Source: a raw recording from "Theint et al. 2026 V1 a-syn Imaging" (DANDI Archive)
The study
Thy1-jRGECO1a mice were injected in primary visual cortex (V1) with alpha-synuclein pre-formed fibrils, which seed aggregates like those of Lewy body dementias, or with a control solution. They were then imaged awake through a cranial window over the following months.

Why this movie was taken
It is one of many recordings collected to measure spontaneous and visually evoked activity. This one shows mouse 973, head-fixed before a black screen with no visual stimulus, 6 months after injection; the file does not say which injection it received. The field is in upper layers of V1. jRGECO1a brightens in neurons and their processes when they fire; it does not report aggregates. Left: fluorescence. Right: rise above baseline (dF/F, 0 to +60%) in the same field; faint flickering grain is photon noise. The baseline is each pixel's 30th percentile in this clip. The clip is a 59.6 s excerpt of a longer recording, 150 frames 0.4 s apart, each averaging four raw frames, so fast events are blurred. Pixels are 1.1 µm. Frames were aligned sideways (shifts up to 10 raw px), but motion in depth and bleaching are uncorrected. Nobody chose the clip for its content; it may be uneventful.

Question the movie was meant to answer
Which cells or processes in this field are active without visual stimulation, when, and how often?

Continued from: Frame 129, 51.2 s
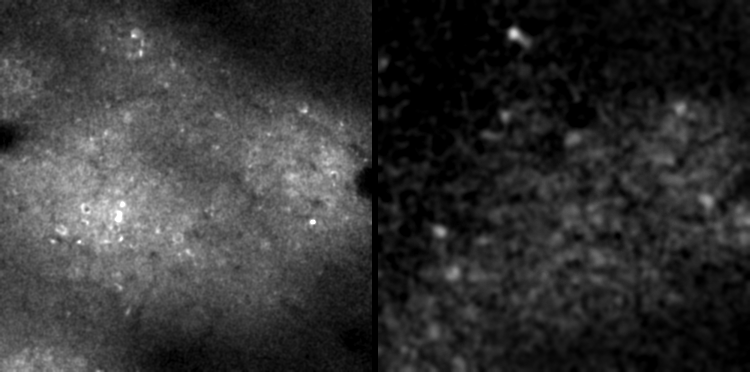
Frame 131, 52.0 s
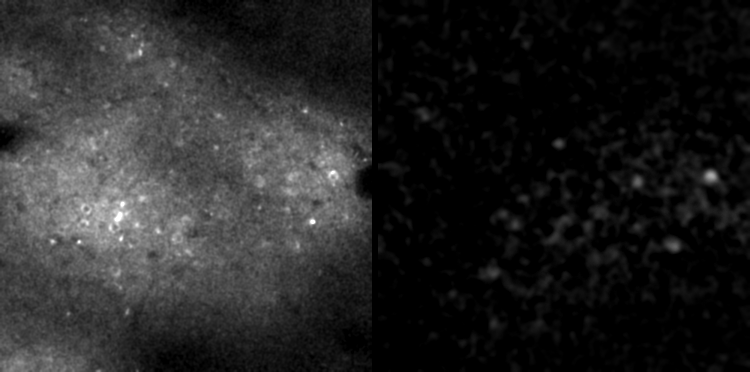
The ringed neuron beside the right-hand vessel is starting a burst. Its faint outline is already present at 51.2 and 51.6 s with no distinct activity signal, then it becomes the brightest cell in the field at 52.0 s while the neuropil around it dims. Calcium entry does this, and its ring brightens because the cytoplasm is where the indicator sits.

Two other cells, left of and below it, rise modestly at 52.0 s. They could be weakly recruited with it, but one coincidence cannot show that. The neuron left of the left-hand cluster loses its signal and its visible body by 51.6 s, and the upper neuron fades over two frames, both at the speed of clearance. The diffuse signal goes first at upper left, then nearly everywhere, while bright resting structures keep their contrast, so neuropil input is probably waning rather than the plane moving.

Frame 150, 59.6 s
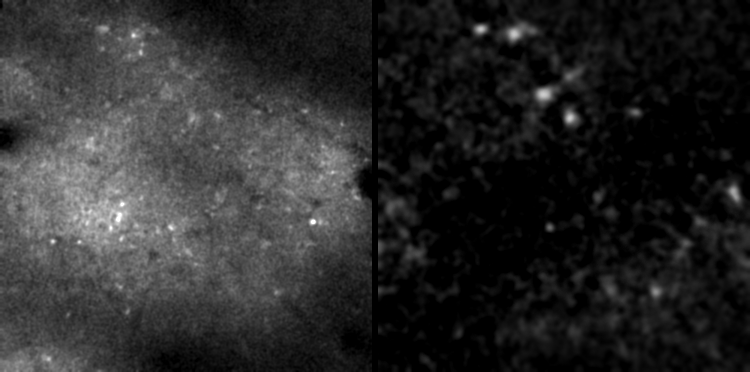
The central neuron, the cell that burst repeatedly in the first seconds, gives the best firing evidence of this closing stretch. It is moderately raised at 54.4 s, peaks at 55.6 s, is still strong at 56.0 s while tissue to its right sits at its floor, and falls from there, as expected when a burst loads it with calcium that is then cleared. The neuron beside the left-hand cluster follows the same course, and one in the upper centre peaks with them at 55.6 s. Three scattered cells peaking in one frame could share an input, but this happens once.

The neuron beside the right-hand vessel peaks at 52.4 s and is nearly gone by 52.8 s. A cell above the cluster is raised from 52.4 s, peaks at 53.2 s and fades by 54.0 s. One at the cluster's lower edge bursts at 54.4 s: its filled body becomes a faint ring in the same place by 54.8 s, so it stayed in the plane as calcium fell. It fires again at 58.0-58.4 s.

The animal probably does move here. At 56.8 s, and again at 59.2-59.6 s, the fixed bright structures lose about 12-21% of their contrast, the clearest blurring of the movie, so cells raised in those frames, including the upper-group and upper-centre cells at 59.6 s, are less certain. Overall, activity is sparse and mostly asynchronous.

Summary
In upper-layer V1, spikes admit calcium into excitatory neurons, and jRGECO1a brightens until that calcium is cleared, which takes only a few hundred milliseconds (the signal halves in about 0.1-0.2 s in V1 of Thy1-jRGECO1a lines [PMC6181368]). Without a stimulus, recurrent and thalamic input and behavioural state probably drive firing. Scattered cell bodies fire brief bursts at different times over a neuropil signal that swings by about 15% either way. After its peak a cell typically keeps a little under half its signal 0.4 s later, and similarly fast falls occur in two steadier recordings of this mouse at 4 months. Depth motion is not the main cause of these changes: small bright resting structures keep their contrast within a few per cent while neuropil and cell bodies come and go, even when the field is darkest (8.0, 24.0, 36.8, 48.0 s). Cell outlines appear and fade because jRGECO1a is dim at rest. The clearest movement is brief, at 56.8 and 59.2-59.6 s, with at most a slight one at 6.0 s; a small drift in depth cannot be excluded. No field-wide synchronous burst of cell bodies appeared.

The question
Largely answered for cell bodies. About 75 soma-sized sites rose clearly at least once. Many rises lasted one frame, and the longest few seconds. The neuron beside the right-hand vessel fired about eight times (around 10, 12, 19, 25, 28, 36, 38 and 52 s). The neuron beside the left-hand cluster also fired about eight times, most clearly at 1.6, 6.0, 34.0, 40.4, 44.8, 46.4 and 55.6 s; its neighbour, active at 32.8-34.4 s, is a different cell. The central neuron burst at 0-4, 46 and 55.6 s, the neuron right of centre at about 1.6, 22.4, 28.8 and 40.4 s, and the upper neuron at about 0.4, 5.6, 41, 44, 50-51 and 54.4 s. Less active cells rose two to five times in the minute. These are minimum counts, because 0.4 s averaging merges bursts and hides single spikes. More cells were raised when the neuropil was bright (correlation about 0.6), more than independent timing would give, although neuropil light leaking into cell bodies could add to this. Dendrites or axons could not be identified as separate active processes. The injection is unknown, so no disease effect can be inferred.

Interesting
First, compact bright structures, including the spot at right, persist from 0.0 to 59.6 s without matching activity. jRGECO1a trapped in lysosomes is the likeliest identity, since it is bright and unresponsive [PMC4846379]; lipofuscin is another. I am confident they persist, less so of their identity. Emission spectra and lysosomal staining would test this.

Second, some active cell bodies look filled while quiet ones look like rings. The same cell can change from ring to filled and back as its signal rises and falls (above the cluster at 38.4-39.6 s; at its lower edge at 54.4-54.8 s). Bright cytoplasm above and below the nucleus probably spills into the image. Nuclear filling has not been seen in Thy1-jRGECO1a mice [PMC6181368]. My confidence is moderate; fast volumetric imaging with a nuclear marker would test it.

Third, the neuropil brightens and dims in waves that favour different regions (upper left at 36.8 s, lower right at 47.2 s), and the number of active cells follows it. Neurons 30-60 µm apart were no more correlated than distant ones, so I favour a broad shared drive over local recruitment. In darkness V1 excitatory neurons respond little to running [PMC5030095], so arousal or ongoing cortical input may matter more. Locomotion and pupil tracking with a calcium-insensitive reference would test it.

